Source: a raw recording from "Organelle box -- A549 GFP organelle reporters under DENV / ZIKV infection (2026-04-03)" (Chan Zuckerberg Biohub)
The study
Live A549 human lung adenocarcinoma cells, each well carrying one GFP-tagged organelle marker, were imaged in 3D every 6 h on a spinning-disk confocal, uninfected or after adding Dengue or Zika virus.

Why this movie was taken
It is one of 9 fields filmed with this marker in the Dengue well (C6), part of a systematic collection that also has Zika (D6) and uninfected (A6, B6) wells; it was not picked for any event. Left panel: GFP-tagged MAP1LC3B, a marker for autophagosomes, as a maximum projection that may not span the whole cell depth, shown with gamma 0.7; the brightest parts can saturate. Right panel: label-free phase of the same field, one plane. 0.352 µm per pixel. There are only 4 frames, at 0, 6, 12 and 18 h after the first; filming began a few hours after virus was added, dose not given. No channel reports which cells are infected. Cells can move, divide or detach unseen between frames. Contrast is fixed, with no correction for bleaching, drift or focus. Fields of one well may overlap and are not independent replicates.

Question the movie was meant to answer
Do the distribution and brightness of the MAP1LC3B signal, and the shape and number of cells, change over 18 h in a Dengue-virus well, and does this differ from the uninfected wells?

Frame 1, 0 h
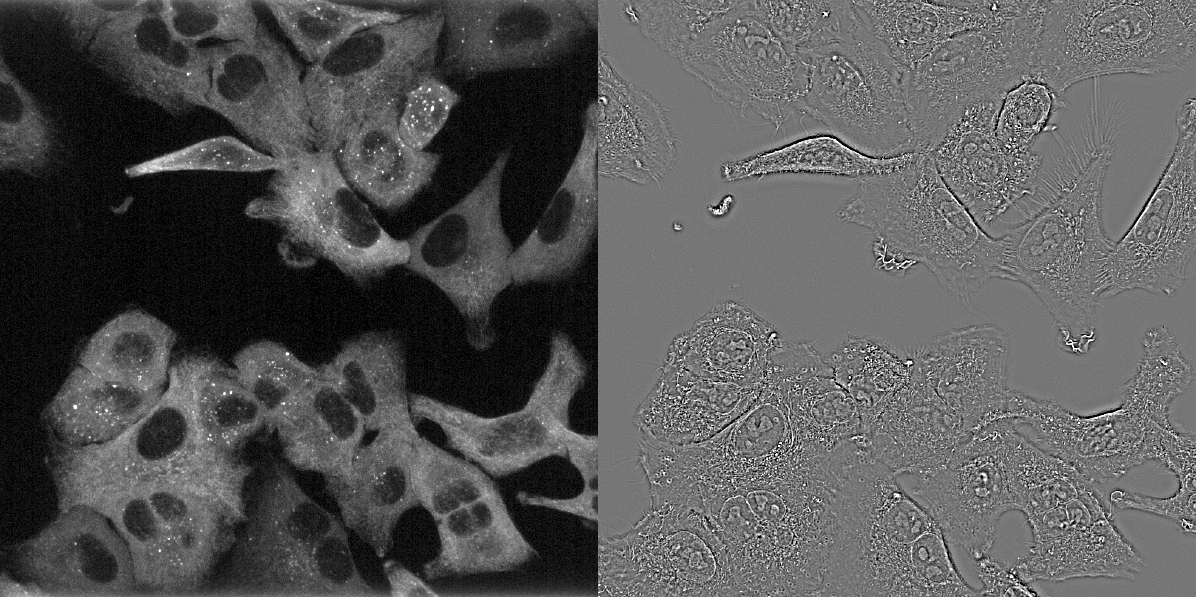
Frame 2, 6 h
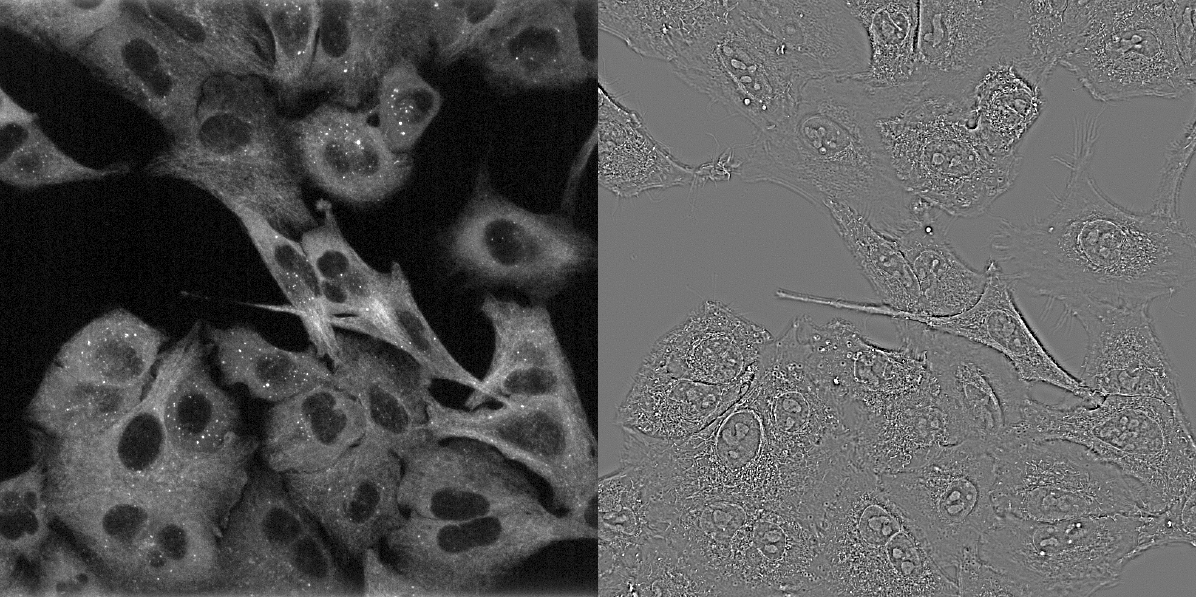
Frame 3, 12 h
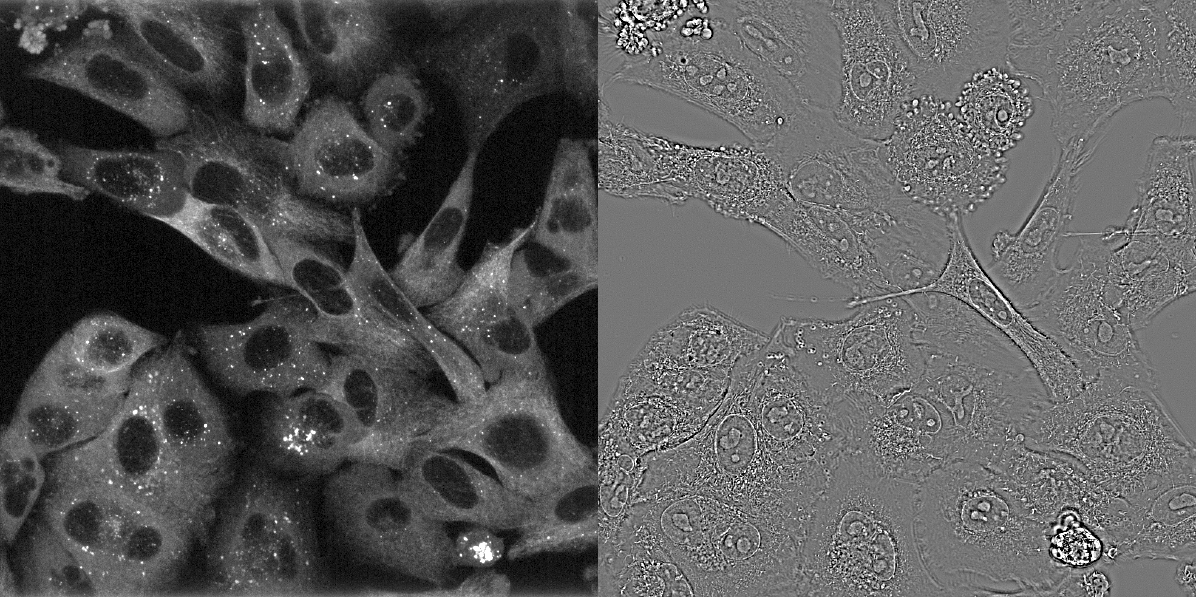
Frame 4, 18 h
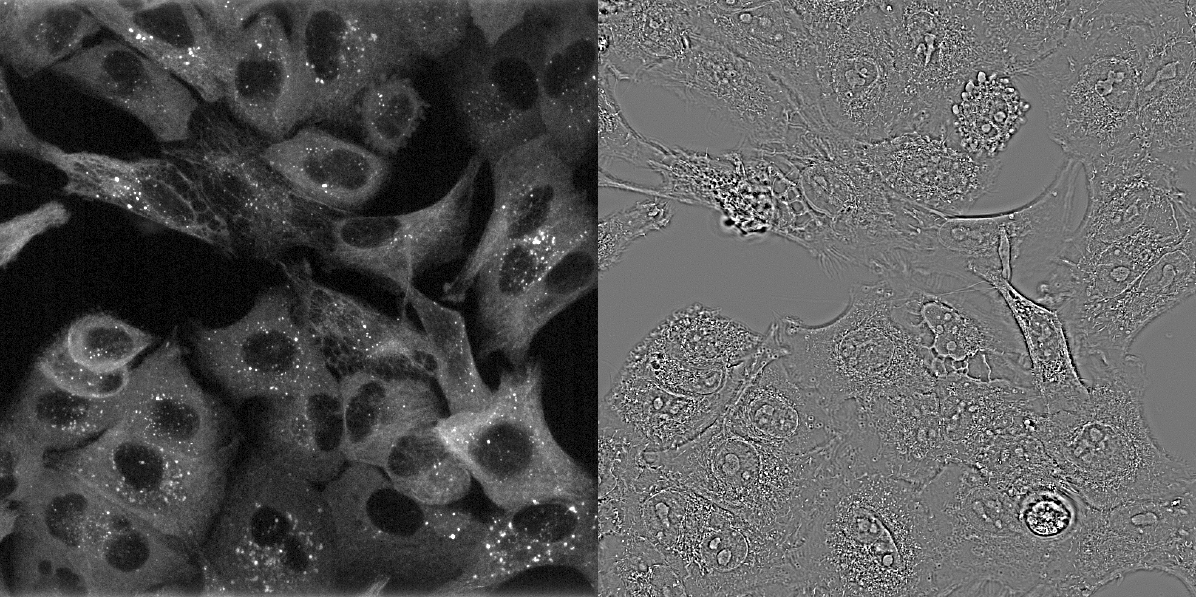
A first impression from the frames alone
Two separate cells become heavily vacuolated, and the vacuole membranes show no LC3B rim. Seen: at 18 h LC3B is confined to a mesh around many rounded spaces a few micrometres wide, with matching outlines in phase. The walls look no brighter than the remaining cytosol, and puncta sit between the spaces rather than around them. Not evident at 12 h. Known: stressed or perturbed endolysosomes and macropinosomes can acquire lipidated LC3 on their single membranes, which would give bright rims. Inference: the missing rims favour swollen ER, or endosomes or macropinosomes without LC3 conjugation, over LC3-decorated vacuoles or giant autophagosomes. Onset within 6 h in two non-touching cells suggests a state change in individual cells, possibly infection or ER stress.

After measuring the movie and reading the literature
Two dengue-well cells fill with clear spaces
By the last time point, two cells in one dengue-treated field contain clusters of dark, clear spaces without an obvious coat of the autophagy protein LC3B, but the images cannot tell what the spaces are, whether a weak coat is present, or whether virus caused them.

The tests that would decide this could not be run: single z-planes, a membrane or compartment label, fluid-phase dextran, viral antigen and blind scoring of all fields. Cause and mechanism are therefore untested.

What is seen: in 2 of 2 reported sites at 18 h, LC3B-GFP is reduced to a mesh around dark spaces several micrometres wide. Cell a is the stronger case. Its spaces read 41-57 on a linearised scale, against 118-321 for cytosol and 10-15 for background, and phase shows matching chambers (0.45, against at most 0.23 in 129 random regions). Cell b is weaker: the whole-cell match is marginal (0.24 against 0.21), the lower cluster matches (0.33) only after a 2 px shift, and its darkest pixels reach the level of gaps between cells. Its LC3B also covers the region where phase shows a nucleus. Some phase texture beside a is debris.

The first reader's key claim, missing LC3B rims, is only partly supported. No obvious strong rim is seen, but one set of walls in b (median 241) is brighter than much of that cell's cytosol. Walls are a few pixels wide in a reduced maximum projection, and there was no LC3-rimmed vacuole to serve as a positive control. The projection cannot create dark spaces in filled cytosol, but it can merge strands at different heights into a mesh and hide rims.

I favour non-autophagosomal, fluid-filled vacuoles (60%); retraction into strands is the main rival and about as likely for cell b. LC3B cannot separate ER from endosomes or macropinosomes.

The mesh is absent at both sites at 12 h, but the cells were not tracked reliably, so rapid onset is inferred.

Among 5 other movies, 1 Zika field has one clear similar cell and 1 dengue field a partial, mainly phase case. The remaining dengue field and 2 uninfected fields show no clear case. Without the main movie that is 1 of 3 virus fields against 0 of 2 controls, unblinded: no evidence for a virus effect. The automated count failed its positive control.

No paper comes with the record. The nearest opened source, PMC6971992, reports Zika-induced ER-derived vacuoles and paraptosis-like death; PMC9267113 reports drug-induced vacuoles in A549 and, in MCF7, vacuoles separate from GFP-LC3. What is left as new is small: live LC3B images of 2 such cells in dengue-treated A549.

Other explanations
1. Spaces between strands of retracting cytoplasm or openings through thin lamella: about 25% overall, about even with vacuoles for b. For: compact central body with radial strands; mesh in formerly flat lamella; darkest b pixels reach gap level. Against: most space readings exceed gaps, though overlap and scattered light could do that.
2. LC3-decorated single-membrane vacuoles or giant autophagosomes: about 10%. For: weak rims are beyond this resolution, and one set of b walls is brighter than much of the cytosol. Against: no obvious strong rim; puncta mostly perinuclear or over the body.
3. Overlap of cells or debris: about 5%. For: debris at a, overlapping layers at b. Against: GFP and phase walls agree at a beyond 129 random regions.
4. Death or culture stress unrelated to virus is a rival cause, not excluded by 2 control fields.

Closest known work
Nearest opened: PMC6971992 (passages), a review: Zika infection forms extensive ER-derived vacuoles and leads to paraptosis-like death, citing Monel et al. 2017 EMBO J (not opened). Same: flavivirus, cytoplasmic vacuoles. Differs: Zika; origin shown by time-lapse and EM.
PMC7508361 (opened at passages): Zika in human myoblasts, paraptosis-like vacuolization at 48 h without autophagy-type alterations by EM. Differs: virus, cell type, assay.
PMC9267113 (opened at passages): Jaspine B induces macropinosome vacuoles in A549; in MCF7, GFP-LC3 autophagosomes did not colocalize with the vacuoles. Differs: drug, no virus; LC3 imaging in another line.
PMC8121593 (abstract only): dengue exposure vacuolates blood monocytic phagocytes. Differs: cell type.
PMC4445067 (abstract only): nonautophagic ER vacuolation by curcumin. Differs: drug, PC-3M cells.
Left as new: only live LC3B images of 2 such cells in a dengue-treated A549 field.

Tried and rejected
Automated GFP dark-hole detector, 6 movies, 24 frames: 26-52 holes per 100,000 foreground px. It ranked lobed nuclei and textured lamella as high as the known cells, so it failed its positive control and its counts are not used for or against.
Global GFP-phase misregistration: best shift in the main movie at most about 2 px; it does not explain the local mismatch in b.
Rim control: the bright curved edge at lower left is a cell margin, not a vacuole rim, so no positive control for rims exists here.
Saturation: 363 GFP-panel pixels at 255 at frame 4; it does not affect the walls.
Projection: a maximum projection cannot darken a filled cytosol, so it did not create the dark spaces, but it can stack strands from different heights into a false mesh, fill spaces, and hide or mimic rims. Downsampling further blurs rims. The 6 h interval and 4 frames make onset and identity uncertain.

